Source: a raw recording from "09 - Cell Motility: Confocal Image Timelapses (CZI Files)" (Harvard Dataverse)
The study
The authors filmed live cells carrying a constitutive red reporter in hydrogels (3D culture inferred) to track cell motility. There are three conditions, Control, Stiff and CondMed (inferred from names: untreated, gel stiffening, conditioned medium), each with three gels and three fields per gel, in four sessions. Species, cell type and gel composition are not stated.

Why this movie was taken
It is one recording of that collection, not chosen for what it shows: CondMed, gel 2, field 2, hours 2-12. Left (grey): red reporter, maximum projection of 27 planes (nominal step 5.67 µm), so depth is lost. Right: the same signal in red over brightfield (grey, middle plane only), used to track gel drift. Both panels show one 639 µm field (10x/0.30; 1.07 µm/pixel). 11 frames, 1 h apart, over 10 h; what hour 0 marks and treatment timing and dose are unknown. Contrast is fixed, with gamma 0.65; the brightest parts saturate. Drift in xy and focus is uncorrected: shared motion is gel or stage drift, and cells may brighten or fade by changing depth. Brightfield objects without red may still carry reporter. Large round outlines are unidentified.

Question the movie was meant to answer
Do the cells move or change shape over these hours, and how, once motion shared by the whole field is set aside?

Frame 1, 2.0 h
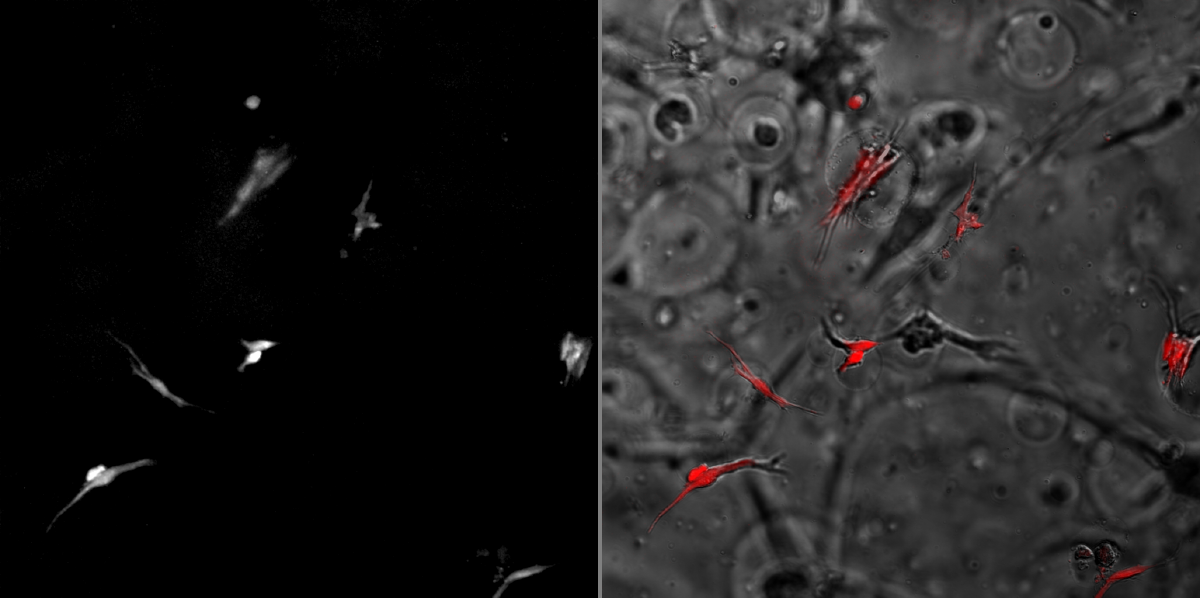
The system is a sparse population of living cells, probably embedded in a soft 3D hydrogel, and most of the reporter-positive ones are spread and polarised. Two cells in the lower left of the field are drawn out into spindles with a thin process at each end. A compact bright cell is short and branched, and the broad cell higher up splits into several parallel processes beside one of the unidentified round outlines. One small reporter-positive body is round, so it could be an unspread, dividing or dying cell, or a fragment. An unlabelled cell with a dark body and long arms, along with blurred fibre-like processes, suggests that the reporter shows only part of the population.

In other 3D cultures, elongated cells like these push out actin-driven protrusions, grip the matrix through integrins and pull the body forward with myosin, often squeezing through or digesting the gel. Conditioned medium could shift that cycle through secreted factors, but a single condition cannot show its effect.

At 2 h, then, the cells already have the long, anchored shape of mesenchymal-like cells. Shape alone does not reveal whether they are travelling; the test is whether tips extend or retract and bodies shift relative to their neighbours.

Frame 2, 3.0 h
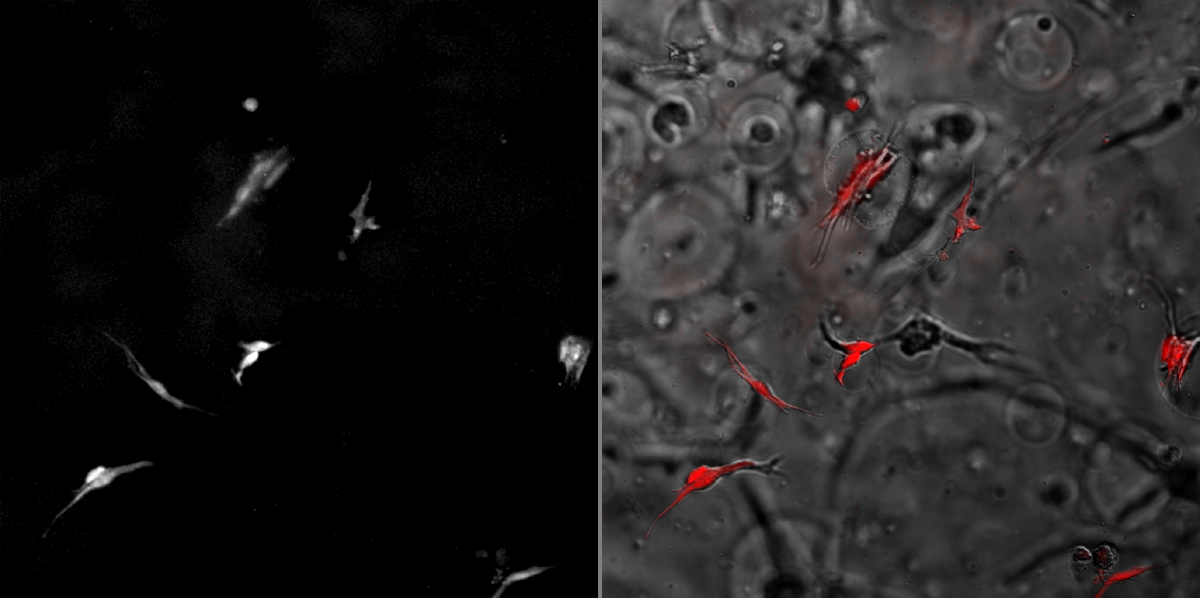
The compact branched cell is the clearest mover in this hour, but it is probing rather than travelling. Its lower process, already a short, rounded foot at 2 h, lengthens by roughly 10-15 µm and splits at its tip into two fine prongs near the rim of a round outline. Its upper arm stays in place and its body, rounded at 2 h, looks more drawn out toward the new extension. The unlabelled branched cell beside it hardly moves, so shared drift cannot explain this growth. Actin assembly probably pushes the tip outward, and a forked end is what a tip testing two footholds could look like; whether myosin then pulls the body after it is not yet seen.

The lower-left spindle loses some of its bright rounded bulge, which could mean the body is flattening along its axis, or only a change in depth. Its poles, like those of the other spindle and the broad cell, nearly hold position, as expected if they are anchored. The small round body has neither spread nor split, which makes active division less likely, though it remains unidentified.

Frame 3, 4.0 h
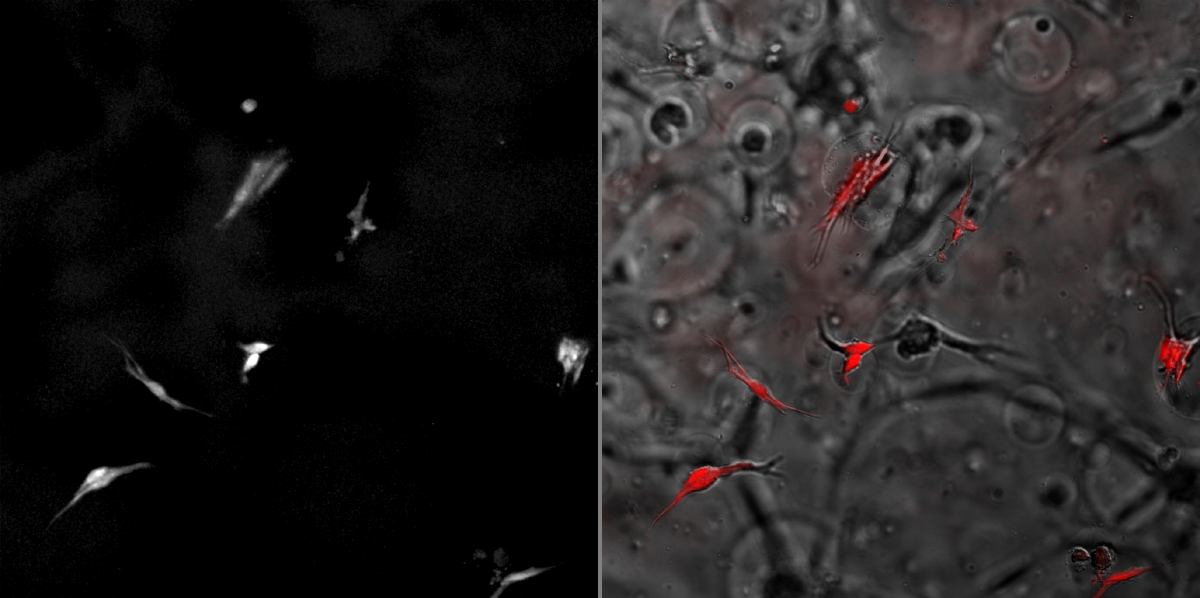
The compact branched cell is still probing: the process it extended by 3 h has not grown further. Its forked end has become a faint, narrow tip, shifted several µm sideways relative to its neighbours, so adhesion there was probably weak. The lower body lobe sits slightly further into the process, perhaps as cytoplasm follows the protrusion, but the upper arms hold their ground and the whole cell has not travelled.

The clearest new change is in the lower-left spindle, whose lower tail shortens by roughly 10 µm while its opposite, forked pole stays nearly fixed. One-sided shortening fits release of a weak adhesion followed by myosin-driven retraction, although the body has barely advanced. A thin tip fading below detection could exaggerate the loss, but the tail looks shorter in brightfield too.

The broad cell's paired processes and the small round body shift only with the slight shared drift, so activity is local to individual cells.

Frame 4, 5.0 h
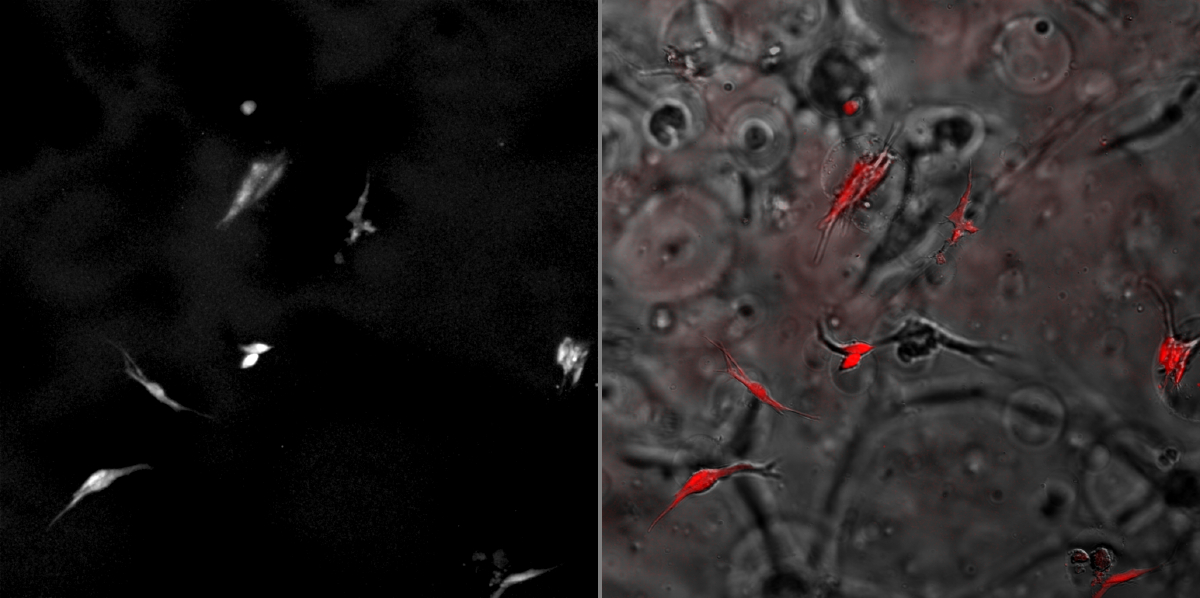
The compact branched cell is withdrawing its exploratory process. The faint lower tip seen at 4 h is gone, and the lower lobe now ends bluntly, about 15 µm shorter and swung sideways, while the upper lobe keeps its place relative to its neighbours. Cytoplasm therefore did not follow a successful protrusion, as I suggested at 4 h. More likely the tip failed to hold the gel, and actin disassembly and myosin contraction drew it back. In collagen, adhesions in pliable matrix often retract this way when contraction exceeds what they can bear [PMC4643399]. So far this is a cycle of extension and retraction without net travel. The narrow waist between the two bright lobes could mean a folded cell or two touching cells; nothing here establishes division.

The broad cell is also drawing in: in brightfield its long lower process shortens by several µm, while its opposite end holds. The lower-left spindle's tail shortens little further, and the other spindle stays anchored. Near the lower right, a dark, unlabelled body, probably a cell out of focus, starts to slide off a round outline it covered until 4 h, so unlabelled cells may be moving too.

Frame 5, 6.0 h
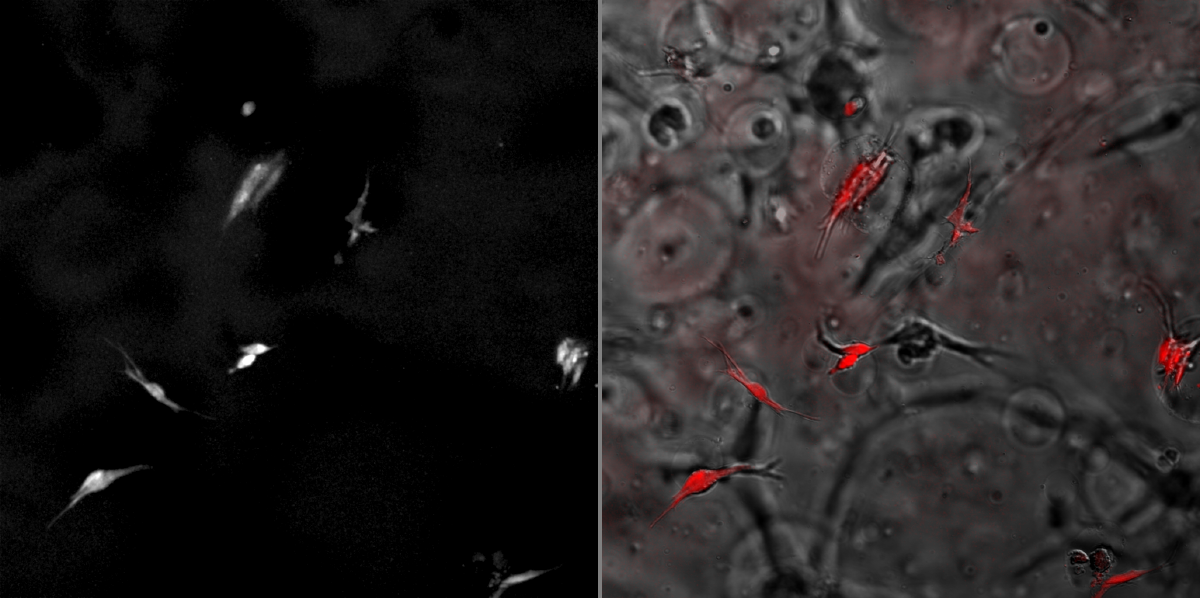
The compact branched cell has started a second round of probing. Its lower lobe, blunt an hour ago, now tapers into a short, dimmer foot roughly 10-15 µm beyond its previous end, while the upper lobe and the unlabelled branched neighbour hold position. Failure of the first process therefore did not end protrusion: the same pole has probably restarted actin assembly, in a direction swung sideways from the first attempt. The two bright lobes now meet more broadly, which slightly favours one folded cell over two touching cells, though overlap in the projection could do the same. The cell still has no net travel.

The broad cell keeps retracting: its long lower process, seen in brightfield, is about 5 µm shorter than at 5 h and roughly 12 µm shorter than at 4 h, while its opposite end stays put. The lower-left spindle nearly keeps both ends, and its body bulges a little more, perhaps from cytoplasm shifting along its axis.

The unlabelled dark body near the lower right has now slid mostly clear of its round outline, some 15-20 µm from its place at 4 h. The labelled cells beside it did not shift with it, so this looks like real movement, although it lies out of focus.

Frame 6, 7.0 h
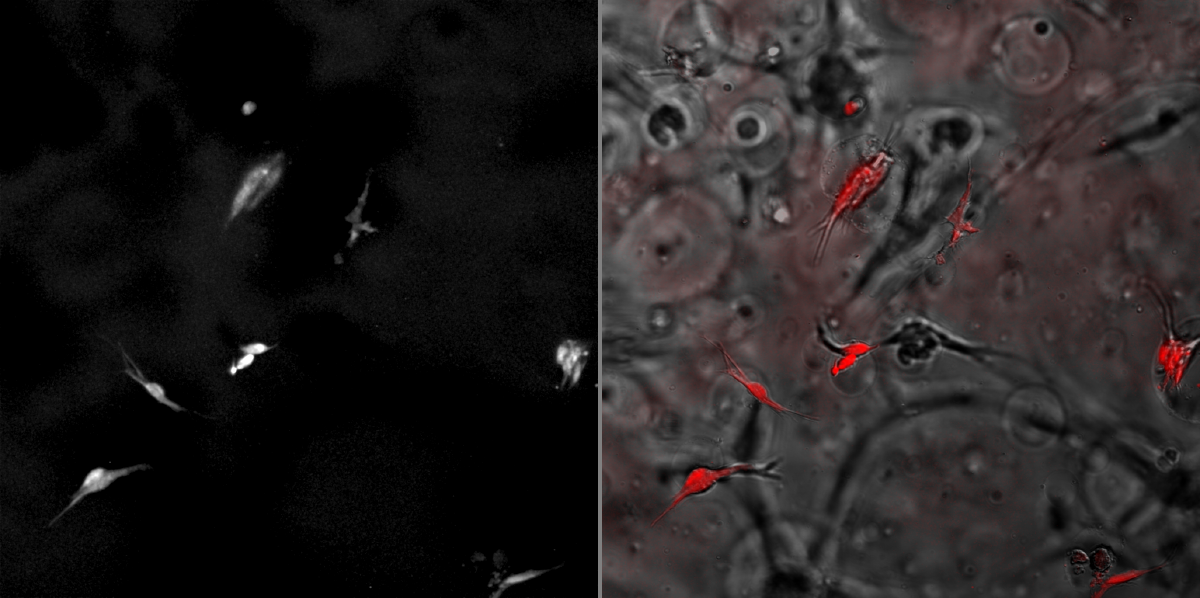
The compact branched cell has stopped lengthening its second process and is filling it instead. The dim, tapered foot seen at 6 h is now a bright knob behind a narrow neck, ending at about the same place relative to the upper lobe and the unlabelled neighbour. Cytoplasm carrying the reporter was probably pushed into the foot by pressure or contraction behind it, which did not happen when the first process failed. A tip rounding up before retraction, a bleb or a change in depth could look similar. The body still has not travelled.

The broad cell's retraction has stopped. Its long lower process is at most 2-3 µm longer than at 6 h and still well short of its 4 h length, while a side process beside it stands out more clearly and its opposite end stays fixed. This could be the turning point between withdrawal and a new extension, though focus affects such thin structures.

Both spindles hold position, but the upper of the two has grown rounder and brighter at its middle since 2 h, as if cytoplasm were collecting there. The small body looks round again, so its earlier narrowing was not lasting.

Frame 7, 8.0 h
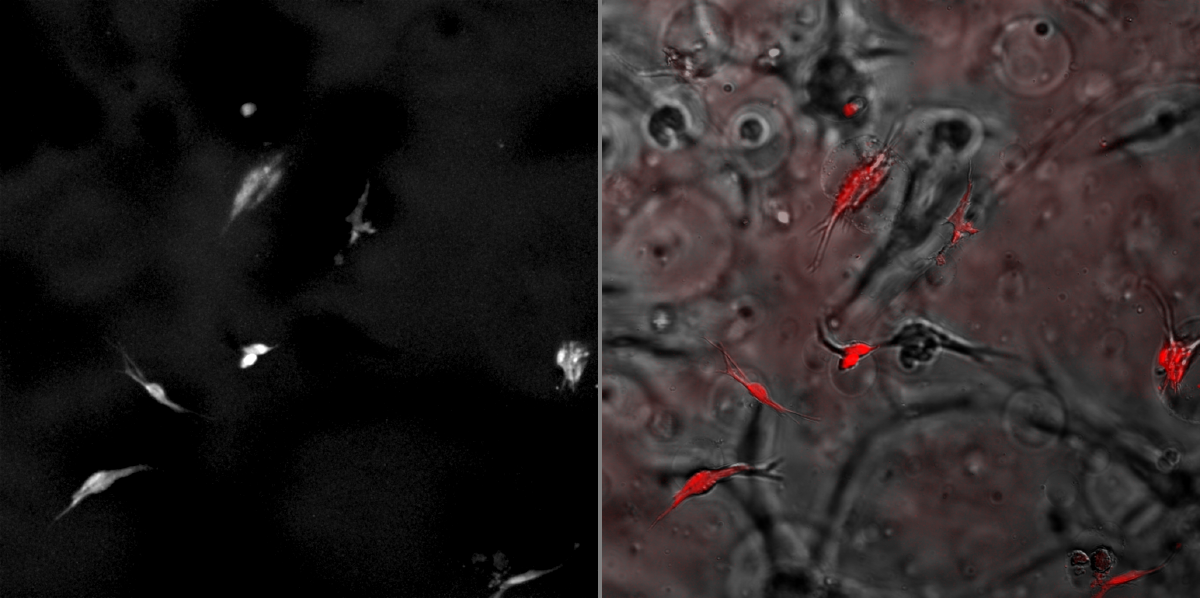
The compact branched cell has abandoned its second process as well. The bright knob and narrow neck are gone, and the lower lobe ends bluntly, about 10-15 µm further back, while the upper lobe holds its place. The lobe is also plumper and lies closer against its partner, as if the cytoplasm in the knob was drawn back into it. My 7 h suggestion that filling marked progress now looks wrong: the knob was more likely a tip rounding up before withdrawal. Adhesion probably failed again, so contraction shortened the process without pulling the body forward; shedding or a depth change is less likely but not excluded.

The broad cell does the opposite: its long lower process regrows by about 10 µm in brightfield, back to nearly its 4 h length, from a body that has not moved. The lower-left spindle is redistributing its contents. Its bulge flattens and the base of its tail thickens, while its opposite pole stays fixed, so cytoplasm probably moved tailward. An unlabelled dark process above the compact pair also reaches roughly 15 µm closer to it. Neighbouring cells thus extend and retract independently, which shared drift cannot explain.

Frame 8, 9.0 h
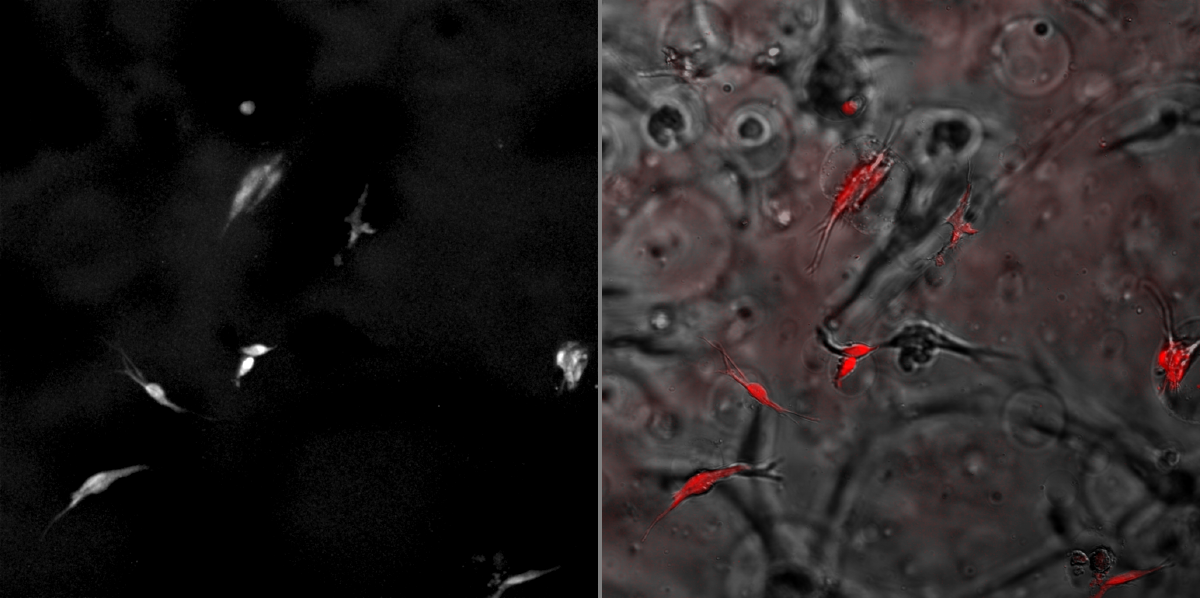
The compact branched cell has begun a third round of probing from the same pole. Its lower lobe, blunt at 8 h, now tapers into a small, dim foot roughly 15-20 µm farther out, while the upper lobe and the unlabelled neighbour hold their places. This time the bright bulk of the lobe also shifts several µm outward, leaving only a narrow junction with the upper lobe. Actin assembly probably pushes the tip out while cytoplasm follows, but the second process also filled before it failed, so this is not yet travel. The sharper separation of the lobes weakens my 6 h preference for one folded cell: two touching cells are at least as likely, though a thin bridge could be hidden and division is not shown.

The unlabelled dark process above the pair advances again, by about 10-15 µm, and now ends at a small round object close to them. An unlabelled cell is therefore extending further than any labelled one here.

The lower-left spindle's tail reaches about 10 µm farther than at 7 h, in brightfield as well as in the reporter, while its forked pole stays fixed, so it is regaining ground lost by 4 h. The broad cell and other spindle stay anchored.

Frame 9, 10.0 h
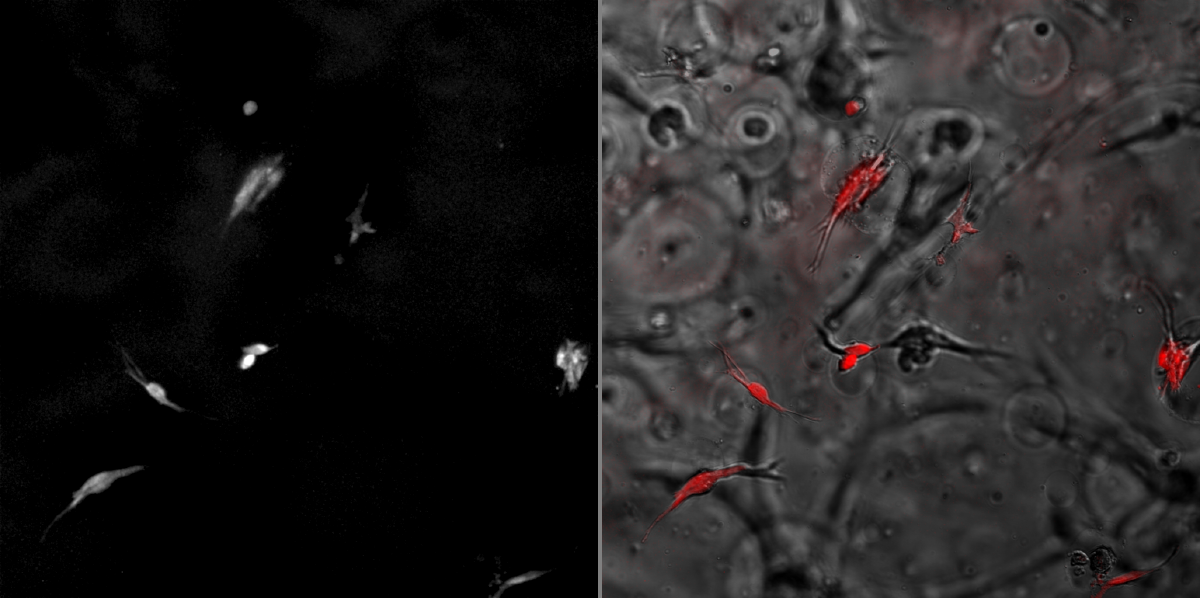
The compact pair of lobes loses its third process within the hour, sooner than either earlier attempt. The foot seen at 9 h is gone and the lower lobe ends bluntly, roughly 15 µm closer to the upper lobe, while that lobe and the unlabelled neighbour hold position. The background haze dims too, so a faint tip could be hidden, but the lobe's bright bulk also moves back by several µm and rounds up. As at 8 h, weak adhesion probably let contraction recoil the cytoplasm, so the outward shift at 9 h was not the start of travel. The lobes press together again but keep a clear waist, which still suits two touching cells, the lower one active, or one folded cell.

The lower-left spindle keeps the tail it regrew by 9 h: it reaches perhaps 3 µm farther despite the dimmer haze, and brightfield traces it to the same end, while the forked pole stays fixed. Its body flattens further into a smooth taper. The unlabelled process above the pair stays where it arrived. The broad cell and the small round body barely change.

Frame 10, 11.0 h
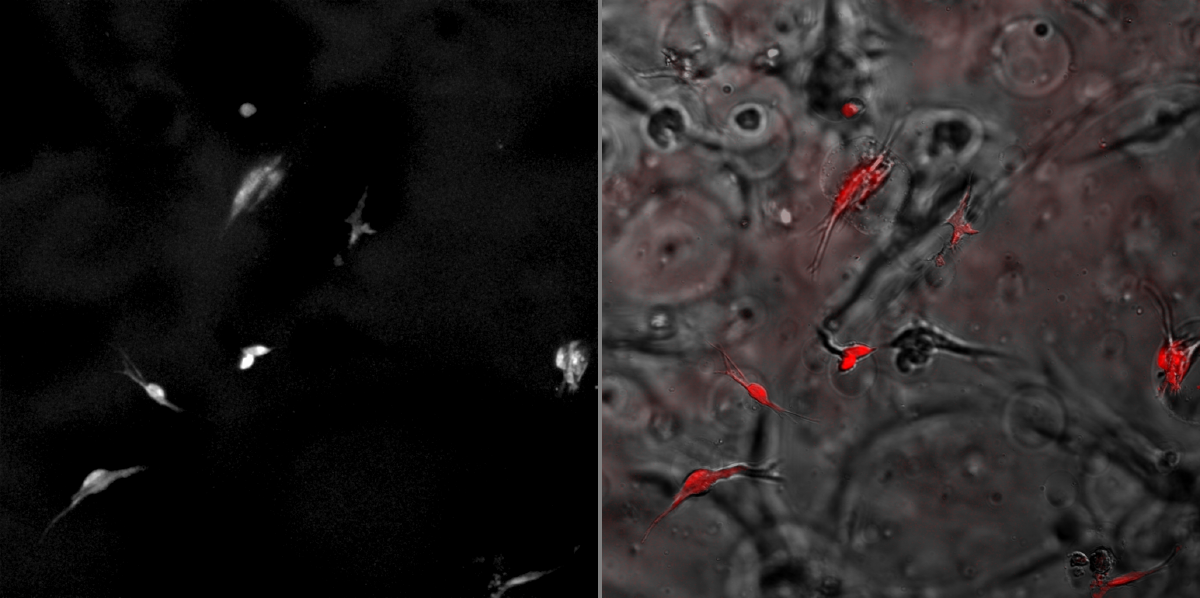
The lower-left spindle is redistributing its contents again without travelling. Its body, a smooth taper at 10 h, gathers into a rounder, brighter bulge and the base of its tail slims, while the arm toward the forked pole keeps its width and both ends stay roughly in place. Contraction of the cell cortex probably squeezes cytoplasm from the tail base back into the body between held poles. As this bulge has flattened and reformed before, it looks reversible rather than a first step in migration, although rotation or a depth change could contribute.

The compact pair of lobes stays in its retracted position. The lower lobe's blunt end has not advanced measurably, so no fourth probe has begun, and the upper lobe looks broader and brighter, perhaps through cytoplasm shifting or rotation. The two lobes remain distinct, so one cell or two is still open.

The other spindle is now at its roundest and brightest, about 15 µm across its middle against 9 µm at 2 h, as its arm toward the faded far tip thins. Brightfield still traces that tip, so reporter-bearing cytoplasm has probably drained into the body without retraction of the process. The broad haze brightens without matching cell movement.

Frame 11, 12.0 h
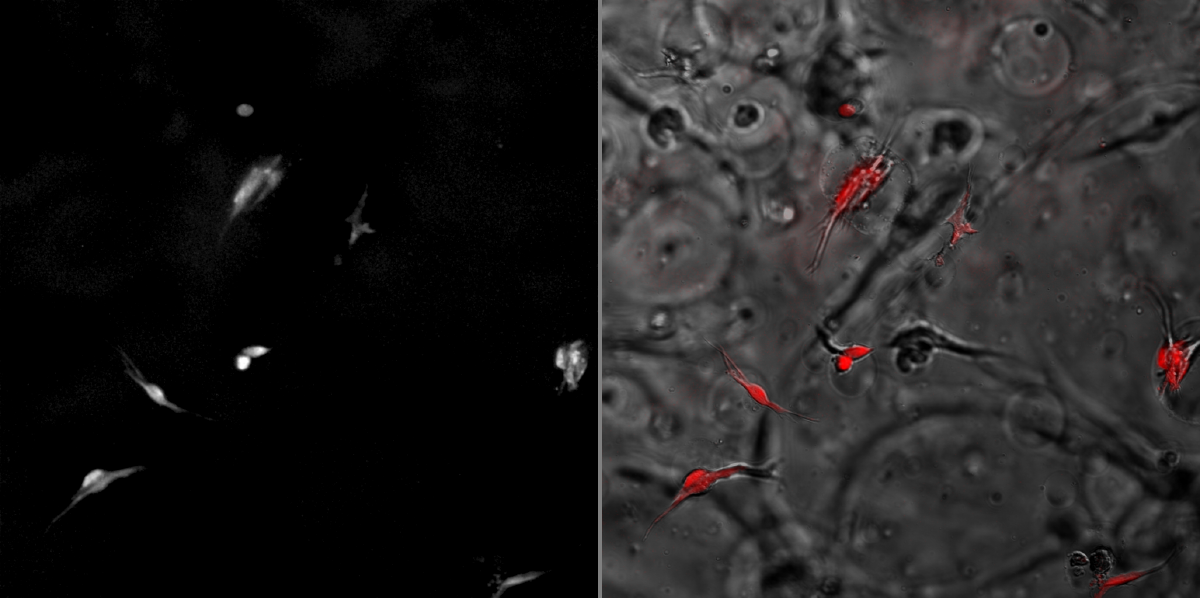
The spindle just above the lower-left one now returns some cytoplasm to its processes. Its bulge, still rounded, narrows slightly from about 15 to 13 µm and dims, while the adjoining arm thickens and reporter reappears in the thin tail that faded at 11 h. The haze dims, so background cannot explain this recovery. Brightfield traced that tail throughout, so refilling is more likely than rapid regrowth. Both poles hold, although rotation could contribute.

In the compact pair, the lower lobe rounds up and shifts about 5 µm sideways while its partner slims into a pointed spindle, leaving a narrow junction. This independent shape change tips my preference toward two touching cells, without showing division. Contraction after failed adhesion probably keeps the lower one rounded.

The lower-left spindle keeps its bulge; its tail base thins further and its tip fades, but brightfield still traces the tail, so this is probably emptying rather than retraction. Across the ten hours, the labelled cells probe, retract and redistribute contents without clear net travel. Whether conditioned medium contributes needs controls.

